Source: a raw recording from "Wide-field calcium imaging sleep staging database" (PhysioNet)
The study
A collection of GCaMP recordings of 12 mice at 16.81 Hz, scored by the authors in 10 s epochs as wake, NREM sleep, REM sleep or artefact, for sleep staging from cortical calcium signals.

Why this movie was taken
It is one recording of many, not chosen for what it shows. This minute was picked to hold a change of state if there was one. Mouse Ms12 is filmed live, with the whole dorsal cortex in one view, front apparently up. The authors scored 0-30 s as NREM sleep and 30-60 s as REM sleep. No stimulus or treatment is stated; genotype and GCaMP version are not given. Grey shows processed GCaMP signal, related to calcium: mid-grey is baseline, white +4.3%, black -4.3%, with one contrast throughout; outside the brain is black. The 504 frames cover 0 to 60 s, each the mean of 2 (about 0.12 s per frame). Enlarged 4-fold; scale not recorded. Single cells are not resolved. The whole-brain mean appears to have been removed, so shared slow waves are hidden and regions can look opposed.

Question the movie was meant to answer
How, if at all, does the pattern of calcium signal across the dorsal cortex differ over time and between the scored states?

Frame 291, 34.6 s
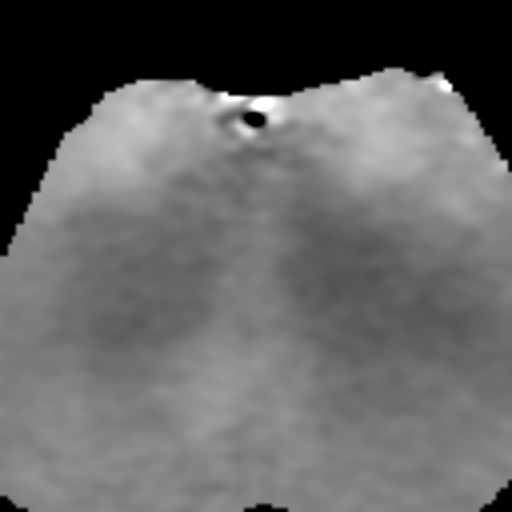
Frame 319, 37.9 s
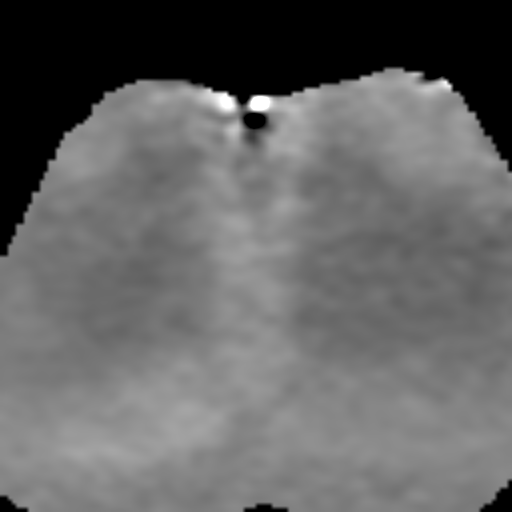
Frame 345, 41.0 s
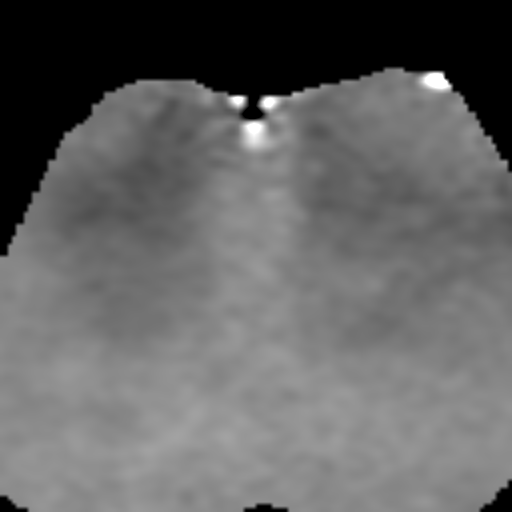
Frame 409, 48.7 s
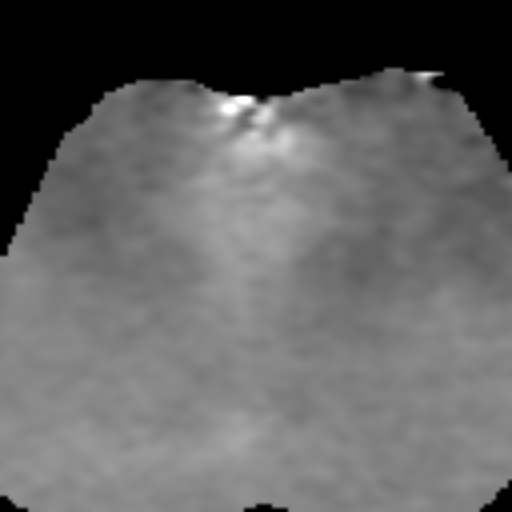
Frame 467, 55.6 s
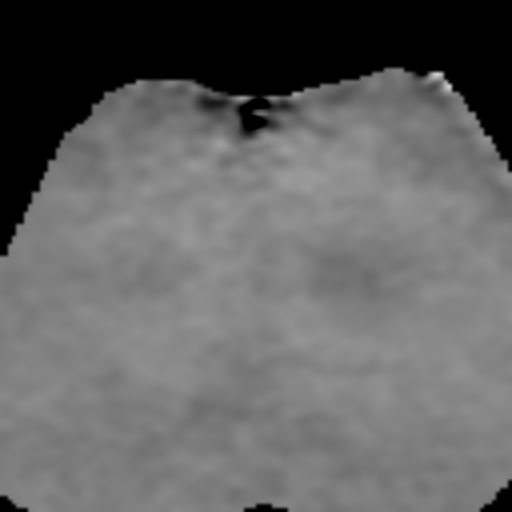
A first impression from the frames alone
Two neighbouring frontal zones swap dominance inside scored REM. In NREM the anterolateral zone is usually above the mean and medial motor cortex below it (15.7, 20.5 s). At 48.7-49.5 s the ranking is reversed, with a crossing near 38.5 s. Subtracting one common mean cannot reverse the ranking of two zones. The lateral fall fits reported REM suppression of motor cortex, but the medial motor rise does not (PMC9653484). Inference: medial and lateral frontal networks may respond differently to REM neuromodulation. Slow blood-volume change around the midline vessels is the main rival, and another REM period of this mouse lacked the long medial strip.

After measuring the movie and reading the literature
Frontal zones reverse order as REM begins
In one sleeping mouse, at its one filmed passage into REM sleep, the relative signal of outer frontal cortex dropped within a few seconds while a midline strip rose; the reversal is real in the processed data, but its cause is untested and the midline strip did not recur in the same mouse's other REM recording.

What cannot be tested comes first: there are no raw or reflectance channels, no EEG/EMG, and no second NREM-to-REM transition. Everything below describes one transition in one mouse.

What is seen is clear. As the mouse passed from NREM into REM, outer frontal cortex lost relative signal and a frontal midline strip gained it. Medial minus lateral averaged -1.15% in scored NREM and about +1.03% after 38.6 s, crossing once near 38.1 s. Both hemispheres do it, and it survives removing the sinus.

The lateral fall is the firmer half: 1.0-1.3% within about 2-4 s around 38.5-39 s, whichever reference is used. The midline had been climbing since about 21 s, in scored NREM. Against posterior cortex it mostly recovers from a mid-NREM trough, and stays lower until 45 s. It looks slow on its own and against posterior cortex, but fast against somatosensory cortex in two of four fits, so two separate time courses are suggested, not established.

Processing could have produced the reversal. Subtracting one mean cannot, as the reader argued, but each zone is shown as a departure from its own baseline with 60 s means near zero, and 875 of 1128 region pairs change sign. This pair is the extreme of a graded field, barely above the next (2.18 against 2.16). Weighted regression of the global signal, used in an earlier paper I take to be from the same lab, could also reverse pairs; the method here is unstated. Pairwise frame averaging could not do this.

The other REM movie speaks against generality: 0 of 1 repeats it. Medial leads in 69% of REM frames but the order crosses four times within REM, the strip is below its flanks in 3 of 3 REM epochs, the largest medial excess is in scored wake, and lateral cortex makes equal jumps inside REM. Lateral fluctuation also fell before the step.

The likeliest reading (about 50%, inference) is the known REM layout, motor low with retrosplenial and visual high, as in PMC9653484. The medial rise is less odd than claimed, since medial prefrontal calcium peaks in REM (PMC10602053), although not in this strip. Midline vascular or overcorrection residue may contribute substantially to the rise: it hugs the midline, is patchy, and REM blood-volume changes are large. Only the medial-lateral split within frontal cortex would be new, and its cause is untested.

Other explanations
1. Vascular or correction residue along the midline: about 45% as a contributor to the medial rise, 20% as main cause of the swap. For: the strip follows the sagittal midline and joins a curved posterior-left band; the high-pass map is patchy beside the midline; REM brings very large blood-volume changes (PMC7758068); the sinus affects ACC signals in GFP controls (PMC12119086); an earlier paper that I take to be from the same lab notes possible overcorrection (PMC5648115). Against: strip wider than the sinus, sinus not the peak; uncorrected blood-volume increase should darken. Left-right bank correlation (0.74 NREM, 0.60 REM) does not help, since bank-sinus is 0.64/0.52. 
2. Processing: about 25% as main cause. Subtracting one common value cannot reverse two zones, as the reader says. Region-weighted regression of the global signal plus temporal detrending can; PMC5648115 used both, and what was done here is unstated. Zone 60 s means are near zero (-0.11, +0.21), and 875 of 1128 pairs reverse, so reversal itself is ordinary. 
3. Separate REM recruitment of medial M2/cingulate cortex: about 5%. For: mPFC pyramidal calcium is highest in REM and rises before it (PMC10602053). Against: medial below posterior until 45 s, strip absent in fc11 REM, slow medial course depends on reference. 
4. Noise, hot spot, saturation, repeated or spliced frames: excluded (0.21% saturated, no jump at the crossing, 0 identical frames). These percentages are judgements and the mechanisms can overlap.

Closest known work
Nearest: PMC9653484 (opened), widefield GCaMP6s in head-fixed mice with global signal regressed. Same: motor cortex suppressed and retrosplenial/visual cortex raised in REM, RSP lowest in NREM, REM-like states increasing in the 20 s before REM. Differs: the passages read treat motor cortex together and report no medial-lateral frontal swap; figures not viewable (captions of Figs 1e, 2c, 3a suggest maps that may show it). Left as new: only the medial-lateral split within frontal cortex, in one transition. 
PMC10602053 (opened): infralimbic pyramidal calcium highest in REM; its discussion cites motor-cortex cells most active in REM, so a medial motor rise does not contradict all prior work. Deep photometry, not this strip. 
PMC7758068 (opened) and PMC6299136 (opened): large REM blood-volume changes. PMC12119086 (opened): sinus occlusion in ACC. PMC6596907: tried, not available.

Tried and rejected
- Hot-spot spill-over, sinus only, one hemisphere, one ROI: rejected. 
- Left-right bank correlation as proof of neural origin: rejected, the sinus correlates nearly as well. 
- Sign reversal as unusual: rejected, 875 of 1128 pairs reverse. 
- My earlier claim that its size stands out: withdrawn, top grid pair 2.16 against 2.18, and the first grid omitted the most anterior rows. 
- Lateral step as a marker of REM entry: not upheld, equal jumps inside fc11 REM. 
- Medial rise as firmly slow: narrowed, it is fast against S1 in 2 of 4 windows. 
- A fixed REM pattern: rejected for fc11.

